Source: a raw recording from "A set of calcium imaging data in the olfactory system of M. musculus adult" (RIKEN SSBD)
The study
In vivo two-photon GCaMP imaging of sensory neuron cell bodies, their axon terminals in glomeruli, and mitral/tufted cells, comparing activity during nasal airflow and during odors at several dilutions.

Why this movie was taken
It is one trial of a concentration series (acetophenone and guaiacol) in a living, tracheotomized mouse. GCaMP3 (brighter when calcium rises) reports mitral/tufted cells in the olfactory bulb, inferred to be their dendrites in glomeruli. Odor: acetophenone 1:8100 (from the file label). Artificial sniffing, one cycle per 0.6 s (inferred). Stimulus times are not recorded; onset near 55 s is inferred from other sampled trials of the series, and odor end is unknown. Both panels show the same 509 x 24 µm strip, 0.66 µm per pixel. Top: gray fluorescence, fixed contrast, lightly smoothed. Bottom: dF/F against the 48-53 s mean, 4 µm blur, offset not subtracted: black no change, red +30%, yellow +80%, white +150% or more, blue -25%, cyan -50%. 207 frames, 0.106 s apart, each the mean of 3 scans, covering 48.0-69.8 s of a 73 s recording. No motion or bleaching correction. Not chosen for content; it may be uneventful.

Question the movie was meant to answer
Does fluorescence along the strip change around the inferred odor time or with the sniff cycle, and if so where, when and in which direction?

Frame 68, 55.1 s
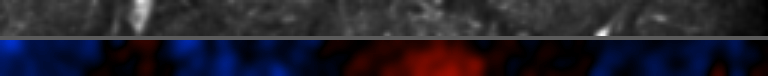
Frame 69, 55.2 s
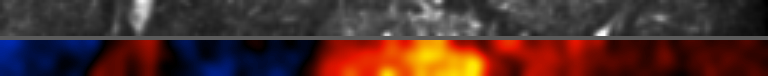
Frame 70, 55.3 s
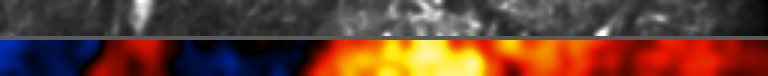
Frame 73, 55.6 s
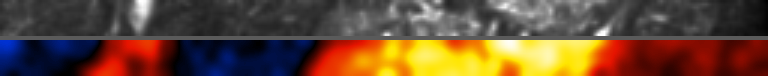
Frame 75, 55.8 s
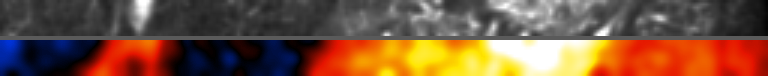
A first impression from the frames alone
Odor suppresses the airflow response from its first sniff and releases it abruptly on the far side. Seen: before the odor both areas swing by about 5-6% either way every 0.6 s. The high due near 55.3 s is already missing, while the first core is only 0.1-0.2 s into its rise. The far side then stays flat and below baseline for nearly 6 s, and one full-sized high returns at 61.2-61.3 s. Inference: suppression this early needs a fast mechanism, either feedforward or lateral inhibition, or an odor effect on the airflow-sensitive sensory neurons. Slow adaptation or network fatigue would not act on the first sniff. Odor-evoked suppression of mitral/tufted cells is known; the interest is the almost complete, immediate and reversible loss of a mechanically driven rhythm in tissue a few tens of micrometers from excited tissue.

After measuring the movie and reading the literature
Odor instantly silences a patch's sniffing rhythm
In one imaged strip of a mouse's olfactory bulb, a small patch that normally flickers with every puff of air through the nose lost that flicker on the very first odor-laden sniff in all five trials examined, while tissue beside it was excited, and the flicker returned about six seconds later; the cause was not tested.

What cannot be tested comes first: there is no blank-odor trial, airflow trace or image of sensory terminals, so the cause and its site remain inference.

Before odor, much of this strip of mitral/tufted dendrites brightens once per artificial sniff. On the far side of the tapered structure the rhythm is 8.1%. The high due at 55.26 s is missing (-3.4% against 12.7+-2.9%, n = 11), in the same cycle in which the first core lights up. All 10 highs due during the odor are below the smallest pre-odor high; 7% of the rhythm is left, and an injected 2% rhythm would have shown. Every one of 12 sub-blocks loses more than half, so averaging did not hide it. The rhythm returns at 61.2 s at full size.

It repeats in 5 of 5 trials: 50 of 50 far-side highs are below the pre-odor minimum, the first one each time. These are repeats in one field, very probably one animal.

The finding is narrower than written. The area between structure and core is reduced, not silenced: 32-62% remains, its first return is full in only 1 of 5 trials, and the first high under guaiacol is only partly cut. Over all unexcited rhythmic bins the median remaining is 21-42%. Swings are 8-9%, not 5-6%. The far-side level at onset is its usual trough (-9.6 against -9.0+-2.1%), so mainly highs are lost. An apparent odor difference (7% acetophenone, 21-40% guaiacol) largely comes from a small guaiacol-excited spot; without excited bins it is 5-7% against 10-23%.

Imaging faults are unlikely. A valve-linked fall in airflow is not excluded; the unequal depth within one trial and regrowth during odor argue against it. First-cycle onset rules out slow adaptation as the cause. I lean to fast glomerular inhibition (about 50%) over inhibition of airflow-sensitive sensory neurons (about 30%); published results pull both ways.

Odor suppression of ongoing mitral/tufted activity is established; the nearest paper opened is PMC8578712, and clean-air sniff rhythm in unresponsive areas is in PMC3610170. What is left is a finer view, the suppression resolved sniff by sniff from the first. The probable source, Iwata 2017, and Economo 2016 could not be read, and either may already show it. I score it as a clean new case of a known kind.

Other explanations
1. Odor inhibits the airflow-sensitive sensory neurons (receptor level): about 30%. For: plateau at the pre-odor trough as if drive were removed (unexcited FAR bins -9.4 to -14.2% against lowest pre-odor values -8.3 to -11.7%); quick return; PMC8059884 finds mitral/tufted suppression nearly always with reduced glutamate. Against: both odors suppress both areas, even at 1:8100 and 1:2700. Decided only by imaging sensory terminals; not possible here.
2. Valve switching lowers nasal airflow: about 12%. For: no blank or pressure trace; every rhythmic unexcited area is reduced in all 5 trials; once excited spots are removed the odors differ little. Against: sniff period unchanged in excited cores (but that rhythm is odor-driven); depth differs strongly between areas in the same trial (FAR 7%, NEAR 52%); NEAR regrows with the odor still on.
3. Spread or scattered odor signal masking or cancelling the rhythm: about 5%. Against: FAR sits at trough level, and scattered core light should add rhythm. It probably does explain part of the residual rhythm in NEAR and the guaiacol FAR residue.
4. Slow adaptation or fatigue as cause of the first loss: about 1%; it cannot act before the first odor cycle.
5. Motion, focus, bleaching, splicing, detector sag: about 2%.

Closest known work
Nearest opened: PMC8578712, passages read: odor-suppressed mitral/tufted GCaMP6f glomeruli, attributed to inhibition of ongoing spiking; persists under GABA-B block, gone under glutamate block. Same: odor suppression of ongoing mitral/tufted activity in glomeruli. Left here: the suppression resolved as loss of individual sniff-locked highs, starting with the first; this is a finer view, not a new phenomenon.
PMC8059884, passages read: suppressive calcium responses accompanied by reduced glutamate. Differs: loss of an airflow rhythm not in the passages read.
PMC6597857, passages read: artificial inhalation; odor- and clean-air-linked suppression, said to be commoner at 2 Hz in Economo 2016. Differs: 0.25 Hz.
PMC7378796, passages read: sniff-locking in GCaMP6f without odor; early hyperpolarization in tufted cells.
PMC3610170, passages read: sniff modulation in clean air and in 'non-responding' areas, neural rather than hemodynamic.
PMC11908152, passages read: more excitation goes with more suppression in other glomeruli.
PMC13116878, passages read: airflow sustains basal glomerular activity, allowing graded decreases.
PMC7335155, passages read: inhibitory sensory-neuron responses exist (nasal rival).
PMC5179112, passages read: inhibitory glomerular input reduces mitral/tufted activity at all phases of respiration.
PMC6474342 (Economo 2016, selective inhibition among glomeruli): tried, not open; likely the closest of all, unread.

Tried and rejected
Could projection or averaging make it? Frames average 3 scans (0.106 s against a 0.6 s cycle), applied equally before, during and after, so they cannot erase only the odor window. Cancellation inside the ROI was tested: in the main movie 12 of 12 two-dimensional FAR blocks lost more than half their rhythm (median 7.6 to 0.9%); all five movies 52 of 60. Detrending order 3, 5 or 7 gives 5, 5, 6%. The excerpt leaves out the earlier 48 s, so baseline stability is known for only 7 s.
Measurements against the reading: NEAR not silenced; one FAR block of 12 not reduced in movie 21; guaiacol FAR bins at about 13-20 um keep up to 92-94% of the rhythm where that spot is excited; NEAR's first return is not full in 4 of 5; FAR post-odor highs reach the pre-odor minimum in only 7 and 9 of 14 in movies 18 and 19.
Dropped: odor specificity as evidence for site; 'near-complete' for the strip as a whole; inhibition far below trough at onset. Signed phase values in a check for the post-odor window were unusable (period 0.605 s slightly wrong) and were replaced by checks with fitted periods. A check was an empty script.

